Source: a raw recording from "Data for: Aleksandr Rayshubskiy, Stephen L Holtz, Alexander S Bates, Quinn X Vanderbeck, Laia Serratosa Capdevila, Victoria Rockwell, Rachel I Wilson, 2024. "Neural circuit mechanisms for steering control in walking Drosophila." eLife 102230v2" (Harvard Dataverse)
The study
The paper concerns neural circuits for steering in walking Drosophila. This deposit holds 177 two-photon trials of the central complex from four experimental and four control flies. Labels suggest GCaMP6f in E-PG compass neurons, with pump puffs (presumably ATP) meant to activate P-EN1 neurons through the channel P2X2.

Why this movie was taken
It is one control trial, inferred to carry P2X2 without a P-EN1 driver, in a living fly inferred to be tethered on a ball. Top: green is channel 1 (inferred GCaMP6f), magenta the red detector (source unknown). Bottom: green dF/F of the same field, black-red-yellow-white for 0 to 2.7, relative to each pixel's 20th percentile. There are 250 frames, 0.2421 s each, covering 0 to 60.5 s. Inferred puffs, from an unlabelled rig channel: 4.2, 14.9, 23.7, 30.2, 37.0, 42.6, 49.7, 56.4 s. Each frame averages 3 volumes of 16 planes (nominal step 4 µm), so depths overlap. Data are smoothed and not motion-corrected, so brain movement can change dF/F. The neuropil is not named (possibly the ellipsoid body); scale and orientation are unknown. Walking is not shown.

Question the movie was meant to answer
Does the green signal change during the trial, where, and does any change relate to the puff times in a control fly?

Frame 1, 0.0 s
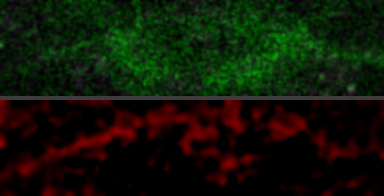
The compass network shows weak calcium signal and no clear activity bump before its first puff, inferred at 4.2 s. The inferred GCaMP6f brightens when calcium enters active E-PG neurons. In other work, E-PG dendrites tile the ellipsoid body ring, and recurrent excitation with broad inhibition keeps one bump of activity that tracks heading. E-PG axons carry it to the protocerebral bridge, where P-EN1 neurons combine it with turning signals and project back with an offset, pushing the bump around the ring as the fly turns (PMC5440168).

The experiment presumably puffs ATP to open P2X2 channels in P-EN1 cells and force that bump to move. Without a P-EN1 driver, this fly should lack the channel there, so puff-locked changes would point to ATP itself, pressure, tissue movement or leaky expression, while bump movement at other times could simply follow the fly's own turning.

Now the labelled neurites form two diffuse lobes around a dimmer centre, possibly parts of the ring seen through overlapping depths. Their dF/F is low and patchy, strongest along the lobes' margins and a strand leading away from one lobe. That edge pattern could be slight brain displacement rather than firing, so I would not yet assign a heading.

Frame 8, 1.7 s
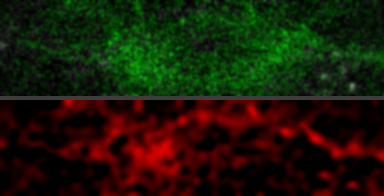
The compass neurons in one lobe are probably becoming modestly more active on their own, since the first inferred puff is still about 2.5 s away. In the lobe whose strand stood out at 0.0 s, dF/F was near baseline through 0.2 s, rose in patches from about 0.5 s, and by 1.7 s filled much of the interior, where raw GCaMP6f signal is also somewhat brighter. The other lobe's interior gained much less. A rise over about a second suits calcium building up as a local group of E-PG cells fires, perhaps a weak bump forming as the fly turns or begins walking, though walking is not shown.

Tissue movement still explains other changes better: the first strand faded by 0.2 s, while by 0.5 s the opposite lobe's margin, its strand and nearby spots that also appear in the red detector brightened together. Some displacement could therefore contribute to the lobe's rise, but spontaneous change is already part of the baseline for judging puffs.

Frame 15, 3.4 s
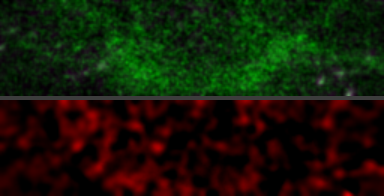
The first lobe's compass neurons are probably quieting after a weak spontaneous burst, still about 0.8 s before the first inferred puff. Its dF/F dipped at 1.9 s, filled the lobe again at 2.2 and 2.4 s, then broke up by 2.9 s and was weak by 3.2 s. A fall over less than a second suits E-PG cells firing less while calcium is cleared and GCaMP6f unbinds it.

Brain movement alone explains this less well: the red-detector spots sit almost where they were at 1.7 s in both 2.9 and 3.2 s, yet the lobe's signal is lower. The opposite lobe's margin and strand do follow position, fading whenever the spots shift (1.9, 2.2 and 3.4 s), which strengthens the earlier movement reading there.

At 2.9 s some signal lay toward the tissue joining the lobes, perhaps a drifting bump, but it did not persist. Control tissue therefore shows second-scale changes without a puff.

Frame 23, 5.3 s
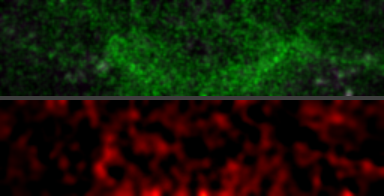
The compass network shows no clear response to the first inferred puff at 4.2 s. The opposite lobe's inner shoulder gains GCaMP6f dF/F by 4.4 and 4.6 s, when a weaker band also crosses the first lobe toward the joining tissue; both are largely gone by 5.1 s. That could be a brief E-PG response or a bump passing with the fly's turning, but the red-detector spots have moved by 4.1 s, stay displaced through 4.6 s and are back by 5.1 s. Tissue movement is therefore the simpler reading. The puff need not have caused it, because the brain has been jerking the same way about every 1.6 s, with shifts near 1.9 and 3.6 s before the puff and 5.1 s after it.

The first lobe's quieting was not lasting: its signal returned at 3.6 s, before the puff, and was weak again by 4.1 s. The opposite lobe's margin and strand brighten again at 4.4 to 4.6 s, when the spots sit about where they did at 2.9 to 3.2 s, so that signal still follows tissue position. With no strong, sustained rise, this fits compass neurons lacking P2X2-driven P-EN1 input, but one puff cannot establish it.

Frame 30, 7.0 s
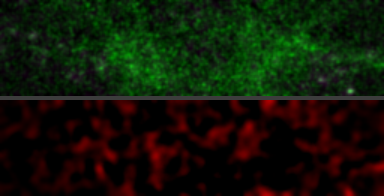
The compass network stays at its weak, patchy baseline, with no delayed response nearly 3 s after the first inferred puff. The lower parts of both lobes and the tissue joining them show more GCaMP6f dF/F at 5.3 and 6.6 s. In between, at 5.6 to 6.3 s, the signal favours the inner shoulder of the lobe nearest the bright red-detector spots, then the interior of the other lobe. The spots sit displaced through that middle period and return by 6.6 s, so tissue moving under fixed pixels explains most of this alternation better than a bump travelling back and forth.

By 7.0 s only scattered patches remain in both lobes. In other work, the recurrent compass circuit holds a bump even without external cues (PMC5306390). Its apparent absence here does not show that the network is silent: E-PG activity may be weak, or the bump may sit in a part of the ring that this view samples poorly. A small heading change could therefore go undetected.

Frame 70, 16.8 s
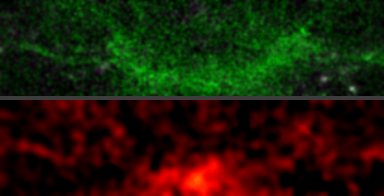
The E-PG network now forms a clear activity bump, and it starts before the second inferred puff at 14.9 s. A weaker trial run comes first: the lower part of the lobe nearest the red-detector spots brightens at 8.0 to 8.7 s, with raw GCaMP6f signal up by about half, nearly 4 s after the first puff and too late to look puff-evoked. The same place gains signal by 13.1 s, is strong by 14.1 s and nears the top of the scale at 15.1 s. Raw signal rises too. The spots jump at 13.1 to 13.4 s but stay nearly fixed from 14.1 s onward, which favours real calcium entry over movement. The lobe's margin and strand brighten together, probably as neurites of the same active cells. The opposite lobe falls below its earlier level, as broad inhibition would predict.

By 15.8 s the bump is fading, and by 16.8 s a weaker peak lies in the tissue joining the lobes, while the opposite lobe's strand gains signal. The bump has probably drifted with the fly's own turning; a puff effect on this later phase remains possible.

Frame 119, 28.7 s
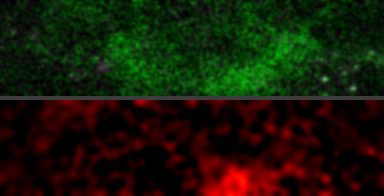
The E-PG network forms a second strong bump before the third inferred puff at 23.7 s, so the puff did not trigger it. The peak in the joining tissue fades by 17.3 s, and for more than 3 s no bump stands out. At 21.1 s a peak appears directly at the lower part of the lobe nearest the red-detector spots and is near the top of the dF/F scale by 21.6 s, without visibly travelling back across the joining tissue. Either the bump returned through a poorly sampled part of the ring or it was too weak to see until then. Raw signal nearly triples there, outlasting a brief spot shift at 21.4 s, and the opposite lobe stays dim.

The bump is still strong at 22.6 s, weaker by 23.3 s and mostly gone by 25.3 s, so its decline begins before the puff. The margin and strand fade with it, supporting neurites of the same cells. Afterward activity is weak and patchy.

This bump had lost about half its signal before the puff arrived, so it can fade without one, although an effect on the final decline cannot be excluded. A weak peak returns to the same lower region by 28.7 s, before the next puff, though the blurred margin suggests some depth shift.

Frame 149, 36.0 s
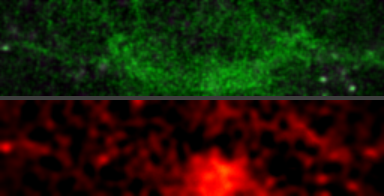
The E-PG bump strengthens before the fourth inferred puff at 30.2 s, then travels across the joining tissue toward the other lobe. The weak peak in the lobe near the red-detector spots reaches the top of the dF/F scale by 29.4 s, about 0.8 s before the puff, while the other lobe stays dim, so the puff did not start this rise. It holds near full strength until about 30.4 s. At 31.1 s a weaker, broader peak spans the joining tissue, and by 32.3 s it reaches the other lobe. The spots shift only a little over this period, favouring activity passing between neighbouring E-PG cells over tissue movement. The near-spot lobe's strand fades as the bump leaves, and the other lobe's strand peaks at about 31.8 s, while the bump is still crossing.

The position at 33.5 s is less certain because the spots shift. No bump stands out at 34.7 s, but one is back by 36.0 s between the joining tissue and the near-spot lobe, before the next puff.

The fly's turning could explain this travel through endogenous P-EN1 input. The decline and travel begin between about 30.4 and 30.9 s, within roughly half a second of the puff, so an ATP or pressure effect on timing remains possible.

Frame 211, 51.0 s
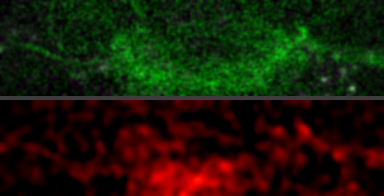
The E-PG network has produced three more bumps at the same place, each starting before a puff and then moving toward the opposite lobe. The bump seen between the lobes at 36.0 s passes into the base of the lobe nearest the red-detector spots and peaks at about 36.9 s, as the 37.0 s puff arrives. It is in the joining tissue by 38.6 s and the opposite lobe by 38.9 to 39.3 s. A weaker bump enters from the joining-tissue side at 41.5 s, peaks as the 42.6 s puff arrives, recrosses the joining tissue by 43.5 s and fades in the opposite lobe at 44 to 46 s. A third appears at the base at 48.6 s, reaches the top of the dF/F scale by 49.3 s, is already weakening by the 49.7 s puff and lies across the joining tissue by 51.0 s.

Raw GCaMP6f signal rises at least twofold each time. The spots shift briefly during each rise, but the bumps outlast those shifts, and the spots hardly move from 50.1 to 51.0 s, supporting real activity. The repeated path suggests that the fly swings to one heading and back. Each departure follows a puff by less than 2 s, so an ATP or pressure effect on movement remains possible; the onsets cannot be puff-evoked.

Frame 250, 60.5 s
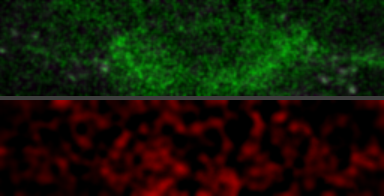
The E-PG network forms another very strong bump before the eighth inferred puff at 56.4 s, then loses it around the puff. A small peak beside the joining tissue at 54.4 s becomes a saturating dF/F peak at the base of the lobe nearest the red-detector spots by 55.2 s, with bright raw GCaMP6f signal and a dim opposite lobe. The spots shift as it rises, but the bump is stronger still at 55.7 s as they settle. The lobe's margin and strand peak slightly later, near 56.1 s, when the base is already declining, before the puff. By 56.9 s the bump is much weaker although the spots barely move, so this decline is probably real. Weak signal then appears in the joining tissue at 57.8 s and the opposite lobe at 58.8 s, possibly a fading bump carried by turning; by 60.5 s no peak remains.

Strong bumps in this control repeatedly start before puffs, arguing against puff-evoked onset. A lagging puff clock is an unlikely explanation: in an experimental fly from this deposit, the bump jumps between lobes within about 0.4 s of every inferred puff. Puffs may instead have been timed to the fly's behaviour or heading. Puff effects on decay or movement stay unresolved.

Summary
E-PG compass neurons, as other work shows, sustain one activity bump through recurrent excitation and broad inhibition, and P-EN1 cells move it as the fly turns. Here the inferred GCaMP6f signal was weak and patchy at first (0–7 s), with some changes following tissue movement. A brief, weak rise came near 8 s. The base of the lobe near the red-detector spots then shows seven strong bouts at about 13–17, 21–24.5, 28.5–31.5, 36–38.5, 41.5–43.5, 48.5–51 and 54.5–57.5 s, each lasting about 1.6–2.9 s at half height. Raw signal there rose two- to threefold. The brain shifted briefly during most rises, but the bumps outlasted the shifts. At each peak the opposite lobe fell below its between-bout level, as expected for a single bump. After the third to sixth bouts the bump crossed the joining tissue into the opposite lobe, faintly so after the seventh; the first faded around the joining tissue, and the second died away with little visible travel. The fly's turning probably drove this. By 60.5 s no peak remained.

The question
Partly answered. The signal clearly changes, mainly at the base of one lobe, then in the joining tissue and opposite lobe. The first inferred puff (4.2 s) evokes no strong response. The other seven each fall within a bout, but every bout reaches half its height 0.8–2.5 s earlier, so puffs did not start them, as expected without P2X2 in P-EN1 cells. In an experimental fly of this deposit the bump instead jumps between lobes within about 0.4 s of all six inferred puffs, which supports the inferred clock and shows what is missing here. Bouts fall to half between 0.3 s before and 1.4 s after the puff, and at least two were clearly declining before it, so puffs are not needed to end a bout. An effect on decay or movement remains possible. Walking data are missing.

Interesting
1. Seven bouts precede seven puffs at one ring position. Puffs may have been triggered by heading or behaviour. In another trial of this fly only two of eight puffs meet a bump there, about what chance predicts, so this is not a fixed rule. Check the raw pump command and trigger code, and run sham puffs at shuffled times.

2. The same base is active every 5–8 s. Several bumps enter from the joining-tissue side (13.1, 36.0, 41.5 s) and most leave through it, which favours the fly swinging to one heading and back over steady circling. I am moderately confident, since the rest of the ring is poorly seen. Compare motion-corrected bump phase around the whole ring with ball rotation.

3. The near-spot strand brightens with its lobe's base, but the other strand follows the joining tissue more than its own lobe (31.8 s). They could be E-PG axons heading for the gall, a known E-PG target (PMC5440168). One ring bump should drive cells of both bridge halves, so this is weak evidence for lateralised output. Separate-plane imaging with a stable red reference would test it.

